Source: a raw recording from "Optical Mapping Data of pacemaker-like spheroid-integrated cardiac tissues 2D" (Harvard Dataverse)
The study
Engineered sheets of neonatal rat ventricular cardiomyocytes (the sink) are joined to pacemaker-like spheroids (the source) and filmed by calcium optical mapping. Four 2D recordings each pair a different source and sink: HCN4/Kir, HCN4/wild-type, HCN4 with KirAAA/wild-type, and wild-type/wild-type.

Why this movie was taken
It is the wild-type source, wild-type sink control of that set. The field holds two rectangular sheets, one above the other, each with a neck and round pad at right; that the pad is the spheroid site is inferred. Left panel: raw fluorescence (gamma 0.8). Right panel: dF/F of the same field, black 0 to white 0.22, brighter meaning higher calcium; the indicator is unknown. No stimulus is recorded, so the tissue is presumed unpaced. The movie has 600 frames 20 ms apart, covering 15 to 27 s of a 30 s, 200 Hz recording; each averages 4 camera frames. Pixel size is unknown. dF/F is smoothed and uses a running 3 s 10th-percentile baseline, so slow drifts are suppressed. There is no motion correction, so movement can alter dF/F at edges; glow outside the tissue is probably scattered light.

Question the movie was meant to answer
Does calcium activity occur without recorded stimulation in this control pairing and, if so, where, when and in what spatial pattern in each sheet?

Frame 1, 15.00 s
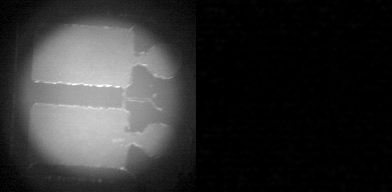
The two engineered sheets of neonatal rat ventricular cardiomyocytes are at rest, with cytosolic calcium at its diastolic level. dF/F is near zero throughout both sheets, their narrow necks and the round pads that probably carry the spheroids. The fairly even raw fluorescence shows indicator-loaded tissue, not activity, and its fall-off toward the rim follows the illumination.

In such tissue, gap junctions pass depolarizing current from cell to cell. An action potential opens L-type calcium channels, and the calcium that enters triggers more release from the sarcoplasmic reticulum through ryanodine receptors. SERCA and sodium-calcium exchange then clear it, so each beat should appear as a brief calcium rise sweeping through the sheet.

A pacemaker source must charge the much larger sheet, the sink, through its neck. Inward-rectifier (Kir) current holds the sink's cells near their resting potential and resists this. Elsewhere in the set, HCN4 adds depolarizing pacemaker current and KirAAA, known as a dominant-negative Kir, weakens that restraint; here both partners are wild type. Neonatal ventricular cells can still beat spontaneously, so the control asks whether activity arises anyway, and whether it starts at the pad or within the sheet. One quiet frame cannot separate a silent tissue from a pause between beats.

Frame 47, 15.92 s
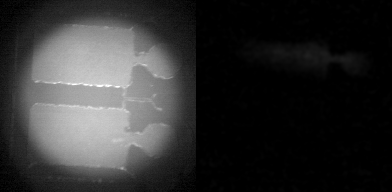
The upper sheet is starting a calcium transient without any recorded stimulus, so the earlier quiet was a pause there, not silence. After about 0.9 s at diastolic level, calcium first rises at 15.90 s in a small, faint patch at the neck-side end of the sheet, toward its outer flank, while the neck and pad are still dark. By 15.92 s the rise has reached the neck, the pad and a band along the sheet. The low dF/F suggests release has only just begun, as action potentials bring calcium in and trigger the sarcoplasmic reticulum.

The band fades toward the end away from the neck and leaves the inner margin dark. That fits excitation spreading from the patch faster lengthwise than crosswise, probably because the myocytes are aligned and coupled best end to end. The early patch points to a focus within the sheet that then invaded the pad, although a single 20 ms frame is thin evidence. In a similar neonatal rat design with control spheroids, spontaneous calcium waves also mostly arose in the sink, at its corners (PMC6864514).

The lower sheet remains at baseline, so it does not share this beat so far.

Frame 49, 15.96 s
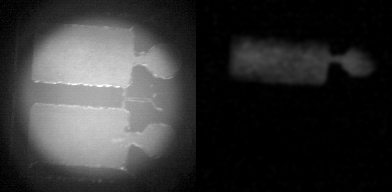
The upper sheet's beat has recruited nearly all of its tissue within 40 ms. By 15.94 s calcium is up at the end away from the neck and in most of the flanks, and by 15.96 s the far corner on the side facing the lower sheet has filled in. The flanks joining after the central band supports slower crosswise spread. Diffusing calcium would be far too slow, so action potentials passed through gap junctions are almost certainly recruiting the cells.

The second 20 ms mostly adds height: dF/F climbs together in sheet, neck and pad, still well below the top of the display range, as release outpaces clearance by SERCA and sodium-calcium exchange. The far end is now as bright as the neck side or slightly brighter, so brightness no longer marks activation order.

The outer margin stays dim, either late or weakly responding. The lower sheet remains diastolic, so the two sheets appear electrically separate for this beat.

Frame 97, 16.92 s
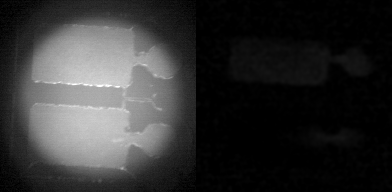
The upper sheet completes its calcium transient, while the lower sheet begins its own. Upper-sheet dF/F is high at 16.12 and 16.28 s, falls clearly by 16.44 s, then fades more gradually to a faint residue at 16.92 s. This slow tail after a fast rise fits SERCA refilling the sarcoplasmic reticulum and sodium-calcium exchange expelling calcium once release ends. At 16.44 s the pad and neck stay brighter than most of the sheet, so calcium probably clears later or more slowly there.

The strip along the upper sheet's outer margin stays dark even at the peak, no brighter than the cell-free gap, so it does not respond measurably rather than responding late.

Calcium is still at baseline in the lower tissue at 16.90 s. At 16.92 s it is up in the lower neck and the adjoining part of the pad, weaker in the sheet just beside the neck and absent farther along. This places early activity at the neck and pad junction, unlike the upper beat, but does not identify the trigger cells. The roughly 1 s lag behind the upper beat far exceeds that sheet's recruitment time, favouring independent spontaneous activity over ordinary conduction between sheets.

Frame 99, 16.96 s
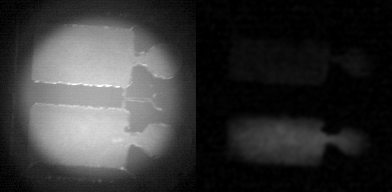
The beat that began near the lower neck has now swept through almost the whole lower sheet in about 40 ms. At 16.94 s calcium is up in the neck, the pad and a broad band of sheet that fades toward the far end and flanks. By 16.96 s those regions have filled in, and the raw fluorescence has brightened too. The strip facing the upper sheet is still dim, either late or weakly responding.

The order from neck to far end, with flanks following, again fits gap-junctional spread of action potentials, faster lengthwise. The pad's dF/F is lower than the neck's, but both rise in the same frame, so the pad appears to respond weakly rather than to follow the sheet. A trigger in the neck or the adjoining pad is therefore plausible, unlike in the upper tissue. A narrow strand loses less current to neighbours, which could help a small focus succeed, though that is a guess.

Meanwhile the upper sheet keeps fading toward diastolic calcium. It shows no new rise so far, consistent with the two sheets beating separately.

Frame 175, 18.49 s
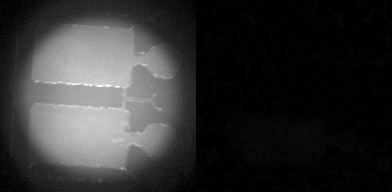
The lower sheet completes its beat and both sheets return to near-diastolic calcium. Its dF/F is strong across sheet, neck and pad at 17.22 s, somewhat lower at 17.46 s and much lower by 17.72 s, leaving only a trace by 18.49 s. As in the upper sheet, a fast rise and slow tail fit calcium reuptake by SERCA and extrusion by sodium-calcium exchange after release ends. Neck and pad fall to half their peaks about 40 ms after most of the sheet, suggesting slightly later clearance there.

The pad peaks near 0.075, against about 0.11 in the sheet. Scaled to its own peak, it rose with the neck and no later than the adjoining sheet, which supports a start around the neck and pad rather than within the sheet.

The strip facing the upper sheet remains dark even at 17.22 s, ending sharply against active tissue, so it is unresponsive rather than late. It may lack coupled myocytes. Patchy brightness elsewhere could reflect local cell differences or contraction.

The upper sheet reaches baseline without responding to this beat, strengthening the case for independent firing. It has not visibly fired again for over 2.5 s since its own onset, consistent with slow or sporadic spontaneous activity.

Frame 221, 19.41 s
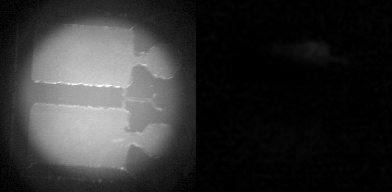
The upper sheet is firing a second spontaneous beat from the same region as the first. At 19.39 s calcium rises faintly in a small patch at the neck-side end, on the outer flank beside the unresponsive margin. By 19.41 s the rise has spread to the sheet beside the neck, tapering lengthwise toward the far end, with a weak extension through the neck. The pad is still essentially dark.

This argues against the pad driving this beat: a focus at the outer neck-side flank probably fired first and is now exciting both the rest of the sheet and the neck. A pad with a slower or weaker calcium rise remains possible. The elongated shape again fits faster lengthwise conduction.

Onset comes about 3.5 s after the first, suggesting slow automaticity, though one interval cannot establish a rhythm. Meanwhile the lower sheet keeps only a barely detectable trace of its own transient and makes no new rise, so it does not share this onset so far.

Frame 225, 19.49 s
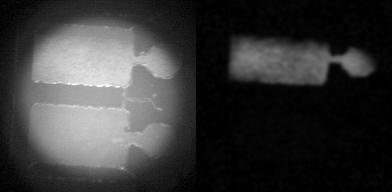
The focus at the outer neck-side flank has now excited the whole coupled tissue, running into the pad as well as along the sheet. By 19.43 s, about 40 ms after the first local rise, calcium is up in the neck, the pad and most of the sheet. The flank facing the lower sheet and the far corner on that side fill in by 19.45 s. Excitation covers the long axis about twice as fast as the short one, so lengthwise spread again outpaces crosswise spread.

The pad was dark at onset, yet quickly rises about as strongly as the sheet. That makes a weak pad response an unlikely reason for its late appearance, and suggests it followed this beat. Invading a small pad is probably easy for the large sheet, whereas a pad driving the sheet would face the opposite mismatch.

From 19.45 to 19.49 s recruitment is essentially over and dF/F mainly climbs, as sarcoplasmic reticulum release still exceeds removal. The outer margin stays dark again, and the lower sheet shows no new rise.

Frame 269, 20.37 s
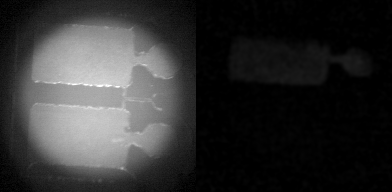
The upper sheet completes its second calcium transient, with release giving way to removal by SERCA and sodium-calcium exchange. dF/F is high at 19.63 and 19.79 s, clearly lower by 19.93 s, and only a faint, fairly even residue by 20.37 s. The time course resembles the first beat, but the peak is about 20% taller (0.118 against 0.099) and the upstroke steeper. The raw fluorescence agrees, so the sarcoplasmic reticulum probably released more calcium or did so more synchronously this time.

Recovery does not retrace activation. The far part of the sheet, excited after the neck-side focus, is brightest at 19.63 s but dimmer by 19.93 s than the neck-side end and the flank facing the lower sheet. The pad and neck also stay brighter than most of the sheet at 19.93 and 20.07 s, as before. Activation delays of a few tens of milliseconds seem too short to explain this, so action-potential duration or calcium clearance probably differs regionally; contraction could add some patchiness.

The lower sheet makes no new rise, about 3.5 s after its own onset. Its previous beat trailed the upper one by about 1 s, so its next onset will test whether that lag is fixed.

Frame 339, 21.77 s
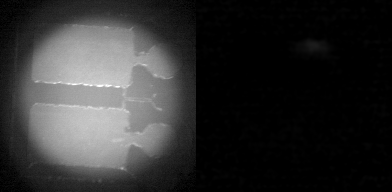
The upper sheet is starting a third spontaneous beat from the same site as before. At 21.75 s a faint patch appears at the neck-side end, on the outer flank right beside the unresponsive margin, and by 21.77 s it is clearly brighter but still small. The neck and pad are essentially dark, which strengthens the case that a focus within the sheet, not the pad, starts these beats. The patch is elongated along the sheet, again consistent with faster lengthwise conduction. Cells bordering unresponsive tissue would have fewer excitable neighbours to charge, which might help a focus capture the sheet, but that is a guess.

Calcium from the previous beat cleared almost to baseline by about 21.07 s, so this beat follows a diastolic pause rather than interrupting recovery. Onset comes about 2.4 s after the last, against 3.5 s before, so the automaticity is irregular. The lower sheet is still diastolic nearly 5 s after its own onset, and it did not follow the second upper beat at the earlier 1 s lag, which argues against a fixed coupling.

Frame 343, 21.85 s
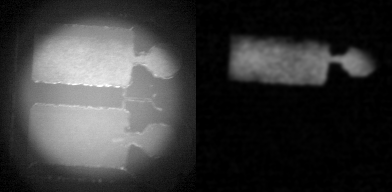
The focus near the outer flank has captured the whole coupled upper tissue, and its off-centre position shows in the order of recruitment. By 21.79 s calcium is up along the outer side of the sheet and through the neck into the pad, while the side facing the lower sheet lags, most of all at its far corner. By 21.81 s that side has largely filled in, so the wave crossed the sheet from outer to inner flank while covering its length even sooner, again fitting faster lengthwise conduction.

The pad was dark at onset and joined within 20 ms, so it followed the sheet again, with no visible block at the neck. From 21.81 to 21.85 s dF/F mostly climbs as calcium release outpaces removal.

The outer margin stays dark although it borders the earliest cells, which further argues that it is poorly coupled or unresponsive rather than late. The lower sheet remains diastolic.

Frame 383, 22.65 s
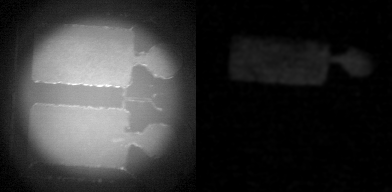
The upper sheet is completing its third calcium transient, and its recovery again follows a regional pattern that does not retrace activation. dF/F is high across sheet, neck and pad at 21.99 and 22.11 s, clearly lower by 22.25 s, then fades more slowly to a faint residue at 22.65 s, as SERCA and sodium-calcium exchange outpace release.

The far end is brightest at 21.99 s, yet by 22.25 s the neck-side end, the flank facing the lower sheet and the pad retain more calcium than the middle of the sheet. The second beat recovered similarly. The neck-side end fires early but clears late, so lasting regional differences in action-potential duration or calcium removal are more likely than activation delay. Contraction may add to the fine mottling.

The lower sheet has stayed diastolic through this whole beat too, now nearly 6 s after its own onset, so its automaticity appears slower or more sporadic.

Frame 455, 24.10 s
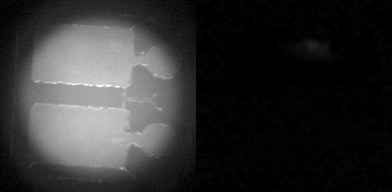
The upper sheet is starting a fourth spontaneous beat, and again a small group of cells within the sheet leads. Calcium appears faintly at 24.08 s on the outer flank of the neck-side end, beside the unresponsive margin, and by 24.10 s it has grown into a patch that is brightest slightly inside the sheet rather than at the neck. Neck and pad are still essentially dark. The site closely matches the earlier onsets, which suggests a recurrent focus, with the pad again unlikely to be the driver.

The previous transient's tail had faded to near baseline by about 23.61 s. Over the last 0.2 s before onset the focus shows no calcium ramp above the noise; calcium there simply steps up. That does not exclude a slow voltage depolarization through membrane currents, or small sarcoplasmic reticulum releases driving inward sodium-calcium exchange current below this resolution; calcium alone cannot decide.

Onset comes about 2.3 s after the last, close to the preceding 2.4 s, so firing may be becoming more regular after the initial 3.5 s interval. The lower sheet remains diastolic, over 7 s after its only observed onset.

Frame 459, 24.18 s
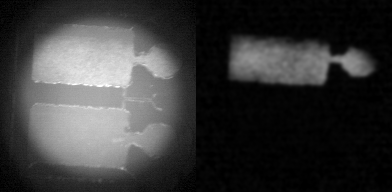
The recurrent focus has again captured the whole coupled upper sheet, with the wave caught partway. At 24.12 s calcium is up in the neck-side end, the outer part of the sheet, the neck and the pad, lower toward the far end and lowest at the far corner facing the lower sheet. Excitation reaches the neck roughly 20 ms after the focus, then crosses the pad from its neck side to its far side over several more milliseconds. That order fits an action potential leaving the sheet through the neck, so the pad again appears to be a follower.

By 24.14 s pad and sheet are nearly all recruited, with the inner far corner still filling. The path closely matches the third beat, which favours a stable focus and fixed conduction pathways over triggers arising at random sites.

From 24.14 to 24.18 s, dF/F mainly climbs as release outpaces removal. The far part of the sheet, activated late, becomes slightly brighter than the neck-side end, suggesting a steeper or larger transient there. The outer margin stays dark and the lower sheet remains diastolic.

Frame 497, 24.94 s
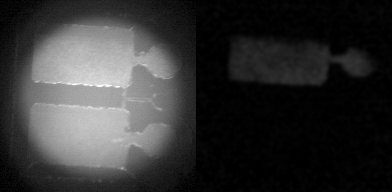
The upper sheet is completing its fourth calcium transient, again shifting from release to removal by SERCA and sodium-calcium exchange. dF/F is similarly high at 24.30 and 24.44 s, so release and removal nearly balance around a broad peak. It then drops clearly by 24.56 and 24.68 s and fades more slowly to about a fifth of its peak at 24.94 s.

The regional pattern repeats: the far part of the sheet is brightest at 24.30 s, but by 24.56 s the neck-side end, the flank facing the lower sheet and the pad retain the most calcium. Its recurrence supports a stable regional difference in action-potential duration or calcium clearance.

This is the tallest transient so far. Peak dF/F has climbed beat by beat, from about 0.10 to 0.12, 0.126 and 0.13, while the intervals shortened. The sarcoplasmic reticulum therefore refills between beats and may be gaining calcium from one to the next. Most calcium is gone within 0.9 s of onset, so bulk clearance probably does not set the roughly 2.3 s interval; slow depolarization or calcium cycling in the focus could.

The lower sheet stays diastolic, now about 8 s after its only observed onset.

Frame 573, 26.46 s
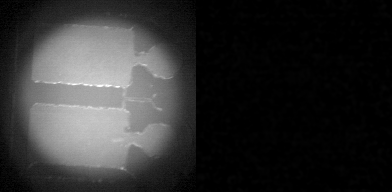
Both sheets are now at diastolic calcium, and the upper one is between beats. Its fourth transient ends in a long, shallow tail: a dim residue at 25.20 s is barely detectable by 25.96 s and gone by 26.46 s. As calcium falls, SERCA and sodium-calcium exchange have less to transport, which probably explains the slowing, although slow indicator unbinding could stretch the tail.

The tail lasts nearly 2 s after onset and so fills most of the recent intervals. This qualifies the earlier suggestion that clearance has little role in timing: bulk removal is early, but residual calcium leaving through the exchanger carries inward current that could still influence the focus.

No new focus is visible about 2.36 s after the last onset, roughly when the recent intervals predict one. The next beat may be imminent or late. The lower sheet has been silent for about 9.5 s since its only observed onset, so its automaticity is clearly sparser.

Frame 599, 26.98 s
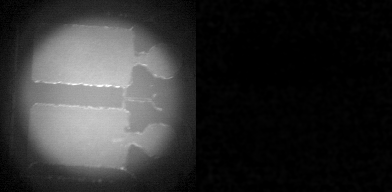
Both sheets stay at diastolic calcium to the end of the movie, with no new focus in either sheet, neck or pad. The upper sheet has now waited about 2.9 s since its fourth onset, longer than the last two intervals (2.4 and 2.3 s) but within the first (3.5 s). This weakens my earlier suggestion that its firing was becoming regular. The focus is probably still depolarizing slowly toward threshold against Kir current, but a subthreshold ramp would not show in calcium, and the running baseline could hide a slow drift.

The wild-type control therefore does beat without recorded stimulation: four times in the upper sheet, irregularly, and once in the lower sheet, which has been quiet for about 10 s. The sheets fire independently. All four upper beats began at the same outer, neck-side flank of the sheet and then entered the pad, so that pad does not act as the pacemaker. The single lower beat began around the neck and pad, so a trigger there remains possible.

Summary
Each sheet of wild-type cardiomyocytes works as a coupled excitable tissue. Action potentials passing through gap junctions probably trigger calcium entry and sarcoplasmic reticulum release, then SERCA and sodium-calcium exchange restore diastolic calcium. Calcium shows this cycle directly, but not voltage or the individual transporters.

Both sheets were quiet at 15.00 s. The upper sheet then beat at about 15.90, 19.39, 21.75 and 24.08 s, at intervals of roughly 3.5, 2.4 and 2.3 s. Each beat recruited nearly all responsive tissue within tens of milliseconds, about twice as fast lengthwise as crosswise. dF/F peaked broadly 0.3 to 0.4 s after onset, had mostly fallen by 0.9 s and left a shallow tail. Upper peaks grew from about 0.10 to 0.13 over the four beats. The lower sheet beat once, starting near its neck at about 16.92 s and filling by 16.96 s.

Both sheets were diastolic again at 26.98 s. Automaticity is therefore present but slow, irregular and unequal between sheets that appear electrically separate.

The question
The movie largely answers this. Calcium activity clearly occurs without recorded stimulation, in both sheets, though an unrecorded stimulus cannot be excluded. The upper sheet fired four times and the lower once, without a fixed lag.

All four upper beats first appeared as a faint patch at one site: the neck-side end of the sheet, on its outer flank, beside the unresponsive margin. Neck and pad were dark in those frames and joined later, so the pad followed. The lower beat (16.92 s) was different: neck and pad rose together, no later than the adjoining sheet, so a trigger at the neck or pad is likely but not resolved within 20 ms. Twelve seconds is too short to establish either rhythm.

The companion recordings set the scale. With HCN4 sources and wild-type sinks, with or without KirAAA, the pad led the neck-side sheet by about 20 to 30 ms and beats came every 0.5 to 2 s; with the HCN4 source and Kir sink, no beat occurred in the same window.

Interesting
1. The upper sheet, rather than its pad, holds a recurrent focus. Residual automaticity there could compete with an engineered pacemaker. In a similar design with control spheroids, spontaneous calcium waves mostly arose at the corners of the sink (PMC6864514). I am confident of the shared site, though each first view is a single faint frame. Longer, faster voltage and calcium mapping, then cutting the neck, would test this.

2. The upper neck-side end fires early but retains calcium longer than the far end, clearly in beats two to four. This could mean regional differences in action-potential duration or calcium removal. I am confident of the pattern, not the cause. Ratiometric calcium imaging with voltage mapping, contraction blocked, and pacing from the opposite end would separate these.

3. Margins of both sheets stay dark during beats: the upper sheet's outer strip, and the lower sheet's strip facing its neighbour. Both fluoresce in the raw image, yet change no more than the cell-free gap, so they do not respond measurably. The upper focus sits on such a border, where fewer excitable neighbours might lighten its load; that is a guess. Staining for troponin and connexin43, plus local stimulation, would distinguish missing myocytes from poor coupling.

